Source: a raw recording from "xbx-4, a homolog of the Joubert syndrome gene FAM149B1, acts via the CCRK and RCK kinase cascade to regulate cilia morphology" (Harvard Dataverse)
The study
The authors examine XBX-4, the worm homolog of the Joubert syndrome protein FAM149B1, in sensory cilia. The deposit holds time-lapses of GFP-tagged XBX-4 in amphid, phasmid and AWA cilia, in wild type and dyf-18 mutants (DYF-18 is the worm's CCRK kinase), with kymographs and particle velocities.

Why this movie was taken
It is one of several recordings of AWA, an olfactory neuron with cilia in the head, in the dyf-18 mutant, for comparison with wild type. All recordings were deposited, including ones filed as not moving or discarded, so particle movement should not be assumed. Grey is XBX-4::GFP, expressed from a gpa-4-derived AWA promoter (promoter and tag order inferred from the file name). Dendrites and tissue autofluorescence may also appear. Live head, one plane, one channel (488 nm), 512 x 512 px, 0.133 µm per pixel; 232 frames, 0.301 s apart, 0 to 69.5 s. No stimulus is recorded; age, immobilisation and orientation are unknown. Light smoothing, fixed contrast with gamma 0.53 (bright spots may clip), no bleach correction. The stack was probably motion-aligned, so shifting black edges or whole-image jumps or rotations can be artefacts.

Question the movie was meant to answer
Where is XBX-4::GFP in AWA cilia without DYF-18, and do any particles move along them, and if so how fast?

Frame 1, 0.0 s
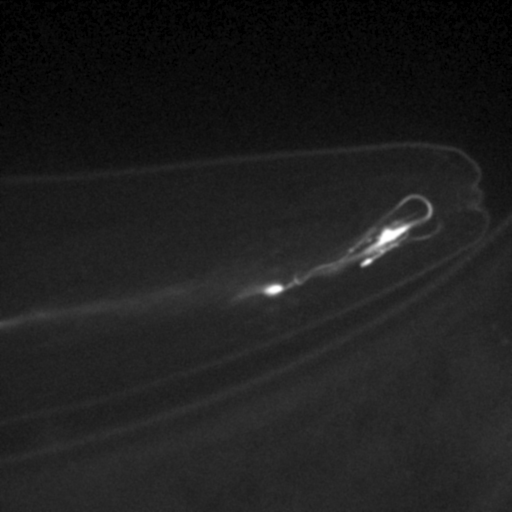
AWA is an olfactory neuron whose dendrite runs forward to the nose and ends in cilia sheltered by the amphid sheath glia. Odour receptors sit in the ciliary membrane, and in wild type the cilia branch into a fine arbor, giving a large sensing surface. Kinesin-2 motors carry IFT trains outward with tubulin and other cargo, and dynein returns them. In earlier work, loss of DYF-18/CCRK left AWA cilia greatly elongated and unbranched, with stabilised axonemal microtubules. This movie asks where XBX-4 sits without that kinase, and whether it rides along the axoneme as IFT cargo would.

At the start, the cilia look long and misdirected rather than arborized. XBX-4::GFP fills thin processes that reach toward the nose. One bends into a strong hairpin and runs back toward the head's interior; a fainter one also starts to turn, but its returning limb cannot be seen. XBX-4 is distributed very unevenly: a large pool about 12 µm behind the nose is probably the ciliary base and periciliary region, while two compact pools farther back could be the distal tips of folded-back cilia. The rear pool lies near the blurred dendrite, so it might instead be a dendritic swelling. Small puncta dot the shafts, but one frame cannot show whether they move.

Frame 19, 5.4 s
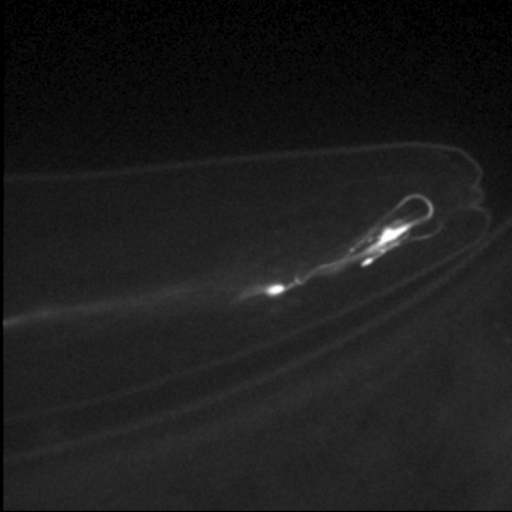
The AWA cilia hold their shape over these five seconds, and XBX-4 stays where it was: the large pool behind the nose, the two compact pools farther back and both hairpins persist, apart from a small shift of the whole head. That fits non-motile sensory cilia, whose axonemes normally remodel over minutes to hours.

The more useful result is that the clearest puncta, including one on the shaft that runs back from the strong hairpin, keep their places relative to the large pool. IFT trains in other worm cilia travel at roughly 0.5 to 1.3 µm/s, so a particle riding one continuously would have moved several micrometres. These puncta are therefore probably anchored or stalled XBX-4, or small swellings of the cilium. Faint moving particles could still be hidden by the bright pools or by the even signal along the shafts. Steady pools do not rule out exchange either, since arrival and departure could balance.

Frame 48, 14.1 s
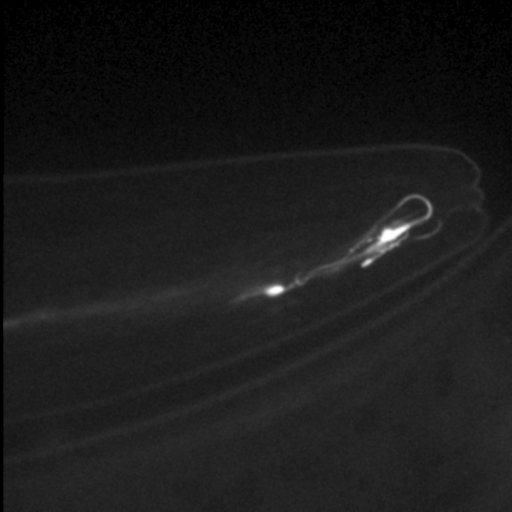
The AWA cilia keep their shape and their XBX-4 pools keep their places over these nine seconds, while the lips shift by about 0.4 µm and settle back, probably from a small head movement. The nearer compact pool does lose about a quarter of its peak signal from about 6 s onward, more than the surrounding tissue. It also broadens slightly as it fades, which fits a slip out of focus plus bleaching better than XBX-4 leaving. The puncta on the returning shafts still keep their spacing from the large pool, now for long enough that continuous IFT would have carried them roughly 4 to 11 µm. This strengthens the view that they are anchored or stalled XBX-4, or fixed swellings.

The strong hairpin is the cleanest place to look for transport, because it lies clear of the bright pools. A train would need several seconds to round it, yet no distinct particle travels along it. XBX-4 there stays smooth, brighter on the nose-facing bend than on the returning limb. That steady difference could reflect more protein in one stretch, or the returning limb leaving the focal plane. Diffusing XBX-4, or trains carrying only a few copies, could still pass undetected.

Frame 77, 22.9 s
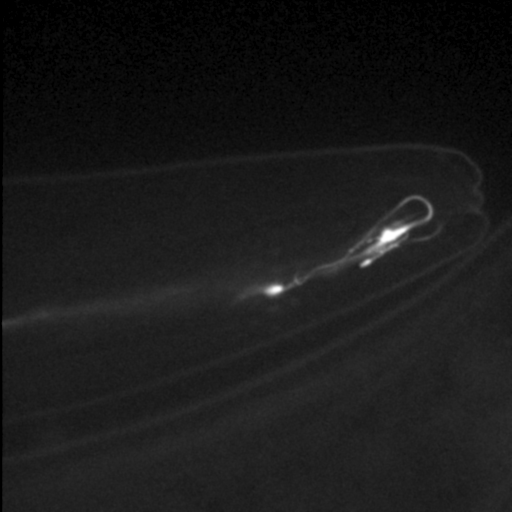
The AWA cilia show no visible growth, retraction or branching over these nine seconds, and no XBX-4 particle can be followed along them. The large pool and the nearer compact pool shift by only about 0.1 µm while the lips move about 0.3 µm, so a small head movement is probably carrying the cilia passively. The puncta keep their order along the returning shafts, which again favours anchored protein or fixed swellings. The rear pool dims by about a fifth between about 18 and 22 s, while the nearer pool hardly changes. A slight tilt that takes the rear pool out of focus explains this better than XBX-4 leaving, though one plane cannot prove it.

The rear pool deserves a more cautious reading than a simple distal tip: a faint tapering tail continues behind it, so the process probably does not end there. XBX-4 may be collecting in a subterminal bulge of an overgrown cilium, or in a swelling of the dendrite. Just ahead of it, a small hook also persists, either a sharp kink, a stub-like side branch or two crossing processes.

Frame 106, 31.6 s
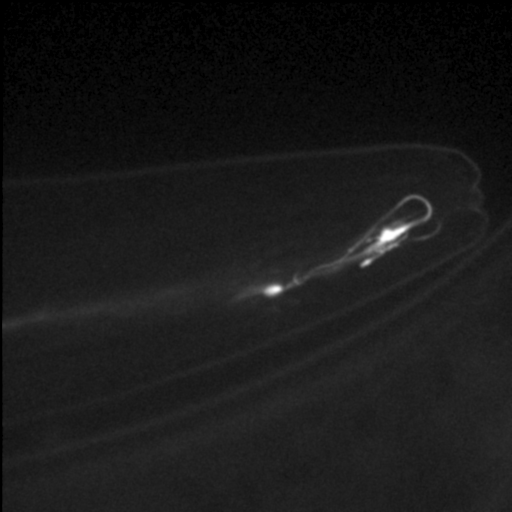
The AWA cilia do not visibly grow, retract or branch over these nine seconds, and no XBX-4 particle can be followed along them. Both hairpins, the hook and the three pools keep their arrangement, with only sub-micrometre shifts as the body wall moves slightly too.

What this stable pattern does show is that XBX-4 can enter AWA cilia and spread far along them without DYF-18, although expression from the transgene may exaggerate how much gets in. Protein that was simply free to diffuse should even out along a shaft this length within minutes. The lasting pools therefore suggest local retention, probably by binding, or simply a wider stretch of cilium holding more protein. Diffusion could still supply the smooth signal around the strong hairpin, with no visible trains needed. Distinguishing slow exchange from true immobility would take photobleaching, and a kymograph would be the better test for faint, fast particles.

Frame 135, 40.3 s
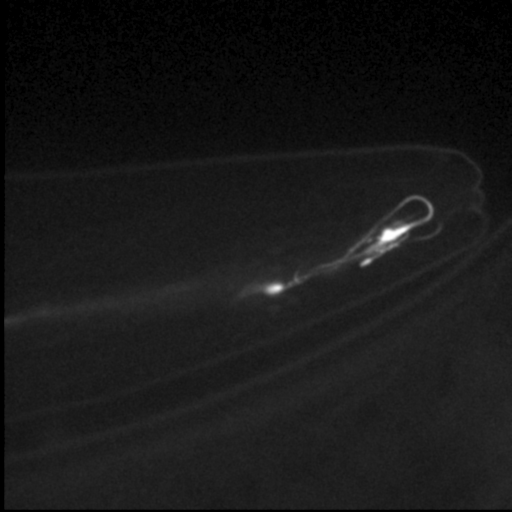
The AWA cilia again show no growth, retraction or new branching, and no XBX-4 particle can be followed along them. The dendrite swings by about 0.5 µm as the body wall beside it moves the same way, while the rear pool follows by only about 0.2 µm and the nose barely moves. The rear pool also dims by nearly a fifth. That fits a slight tilt of the whole head, partly out of the focal plane, or an alignment correction, rather than transport within the neuron.

The dendrite carries a weak, diffuse XBX-4 signal, which fits a supply route from the cell body, where the protein is presumably made. Its slightly brighter stretch stays put apart from that tilt, but the dendrite is too blurred to rule out moving vesicles or small particles.

The main puncta and pools have now kept their arrangement for 40 s, long enough for continuous IFT to cover roughly 20 to 50 µm. Most of the visible XBX-4 is therefore probably not riding trains at this moment, though a small, faint moving fraction remains possible.

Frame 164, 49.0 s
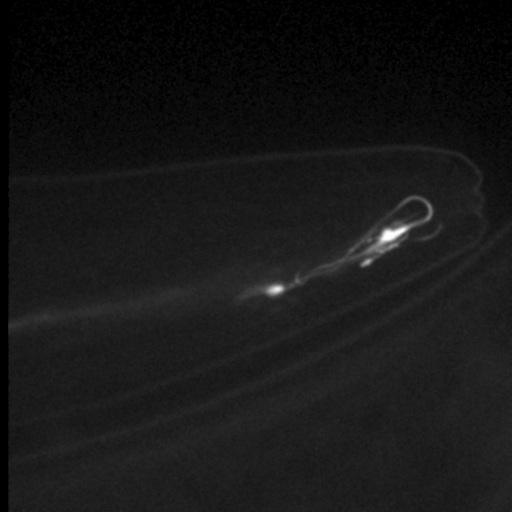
The AWA cilia show no growth, retraction or branching over these nine seconds, and no XBX-4 particle can be followed along them. The pools, puncta and both hairpins keep their arrangement. The earlier tilt reverses: the dendrite swings back by about 0.6 µm. At about 43 s the rear pool brightens within a second or two while the strong hairpin dims. Such opposite, nearly simultaneous changes at two ends of the neuron fit a head tilt moving them through the focal plane, because XBX-4 could not travel between them so fast. The rear pool fades again by 49 s.

The tail behind the rear pool offers a clue to that pool's identity. It is thin and fairly sharp, and it bends away from the line of the blurred dendrite instead of merging with it. The dendrite therefore probably passes at another depth, and XBX-4 is more likely collecting in a bulge of an overgrown, folded-back cilium than in a dendritic swelling. One focal plane cannot prove this, because a connection could lie out of focus. A third possibility is an ectopic branch of the periciliary compartment, which AWA forms when IFT is lost [PMC11593760]. If the cilium reading is right, XBX-4 extends beyond the bulge without DYF-18, so the bulge is not an absolute barrier to it.

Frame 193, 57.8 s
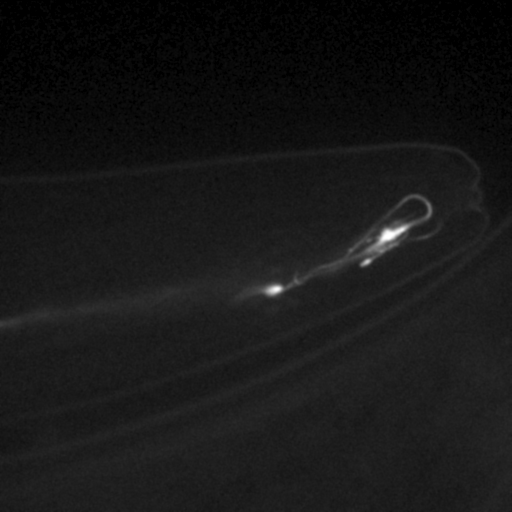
The AWA cilia show no measurable growth or retraction over these nine seconds, and no XBX-4 particle can be followed along them. The large pool, the compact pools and the puncta between them keep their arrangement, and the dendrite's brighter stretch does not travel. This again favours retained XBX-4 over continuous transport.

The lips move by about 0.5 µm, and the outer bend of the faint hairpin dims at about the same time, near 50 to 53 s. The nearer compact pool becomes brighter and narrower by about 56 s, and a punctum on a returning shaft looks slightly sharper. A slight head tilt or focus change explains these together better than XBX-4 redistributing. The hook ahead of the rear pool keeps its shape: a short projection of about 1 µm leaving the shaft. It could be a real side branch, in which case the cilium is not completely unbranched here, but a kink or two crossing processes would look the same. The strong hairpin's nose-facing bend stays brighter than its returning limb despite the tilt, which weakly favours uneven XBX-4 over focus alone.

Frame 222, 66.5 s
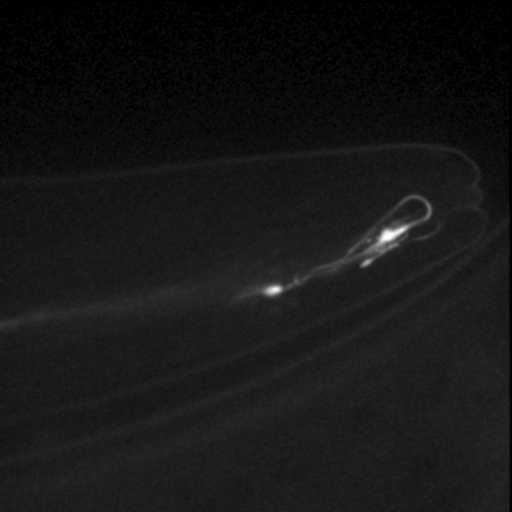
The AWA cilia still do not grow, retract or branch, and no XBX-4 particle can be followed along them. The puncta on the returning shafts beside the large pool stay where they were, with no lasting gain or loss of contrast. The shafts are therefore probably beaded with retained protein or carry small varicosities. The hook ahead of the rear pool stays put but remains too compact to settle as branch or crossing.

Over 66 s, continuous IFT at the usual worm speeds would have carried a particle more than 30 µm, farther than the separation between the large and rear pools. The visible XBX-4 therefore probably sits mostly in stable or slowly exchanging pools in these misshapen cilia. Losing DYF-18 cannot by itself explain that stillness: in three other dyf-18 recordings, XBX-4 trains leave the bright base toward the tip at roughly 0.4 to 0.7 µm/s, similar to about 0.7 µm/s in one wild-type recording.

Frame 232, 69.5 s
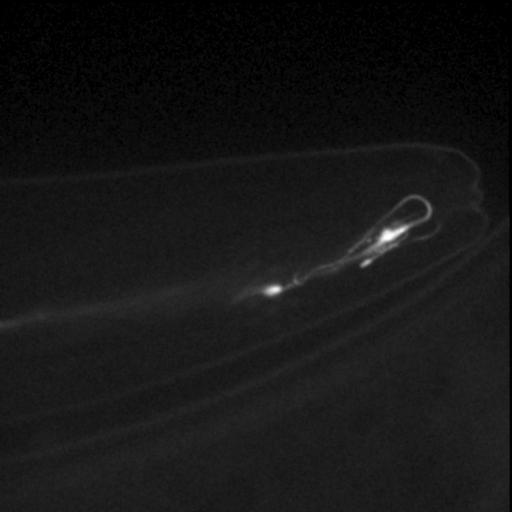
The AWA cilia end the recording as they began: over these last three seconds they do not grow, retract or branch, and no XBX-4 particle can be followed along them. The pools and both hairpins hold their places. The puncta beside the large pool neither move nor clearly change in sharpness, and the hook and tail at the rear pool are also unchanged.

For this animal, XBX-4 spreads far into misshapen cilia without DYF-18 but shows no resolvable transport. Trains adding about 6% or more to the local XBX-4 signal would have stood out on the strong hairpin and the rear shaft; fainter or rarer ones could be missed. Other dyf-18 animals do move XBX-4 outward, so the stillness is probably a state of this cell or animal, such as halted IFT or XBX-4 not loading onto trains. The stable shape does not decide between these, because wild-type AWA cilia keep their architecture for hours after IFT is blocked [PMC11593760].

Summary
AWA samples odours through cilia at the nose, which kinesin-2 and dynein normally build and maintain by IFT. In this dyf-18 mutant, the cilia are already misshapen at 0 s. XBX-4::GFP fills thin shafts, one turning back in a strong hairpin short of the lips and another fading as it starts to turn (the faint hairpin). A large pool, probably the ciliary base and periciliary region, lies about 12 µm behind the nose. One compact pool lies about 5 µm farther back and another about 17 µm back, and the dendrite carries weak signal. From 0 to 69.5 s, no growth, retraction or branching is visible, and the pools and clearest puncta keep their arrangement. The pools shift by 0.2 µm or less between the times compared, while the lips, body wall and dendrite move by up to about 0.6 µm and swing back, so this is passive tilt, focus change or alignment. The compact pools dim and partly recover (rear pool 20 to 26 s and near 43 s, nearer pool near 55 s), as focus changes would produce, over a gradual loss that fits bleaching. The stable shape fits axonemes that remodel slowly, and the lasting pools suggest retained XBX-4.

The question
Largely answered for this animal. Without DYF-18, XBX-4 enters AWA cilia and spreads along the folded shafts, concentrating in the probable base, two compact pools and beads. Base and tip identities remain inferred. The clearest puncta hold their places within about 0.2 µm. At the full 0.3 s rate, no moving particle appears on the strong hairpin or the rear shaft, where trains adding about 6% to the local signal would have been detected (nearer 8% on the faint hairpin). No speed can therefore be given; fainter or rare particles, and any hidden by the large pool, remain possible. This is not the general rule without DYF-18: in three other dyf-18 recordings, XBX-4 trains run outward at roughly 0.4 to 0.7 µm/s near the base, and at about 1.2 µm/s along a folded-back limb in one. One wild-type recording shows about 0.7 µm/s. DYF-18 is thus not required for XBX-4 to move, and the stillness here is probably particular to this cell or animal, for an unknown reason.

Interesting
1. The strong hairpin turns smoothly about 7 µm short of the lips and keeps its shape. Overgrown cilia may be deflected by the sheath glia's pocket, or their microtubules may be abnormally curved. The fold is clear, its cause a guess. Imaging glial and ciliary membranes together during development, with electron microscopy, could separate these.

2. This animal's XBX-4 is still while siblings of the same genotype show dense trains. IFT may have halted here, or XBX-4 may not be loading. AWA forms ectopic periciliary branches when IFT is lost [PMC11593760], so some thin processes here, including the tail behind the rear pool, could be such branches rather than folded cilia; this is a guess. Imaging an IFT protein together with XBX-4 and a transition-zone marker would test both ideas.

3. The strong hairpin's nose-facing bend stays brighter than its returning limb, and shafts beside the large pool look beaded. XBX-4 may bind particular axonemal stretches, or the cilium may vary in calibre or number of overlapping shafts. Confidence is low in one plane. Z-stacks comparing XBX-4 with a membrane marker and inert cytosolic protein could distinguish these.

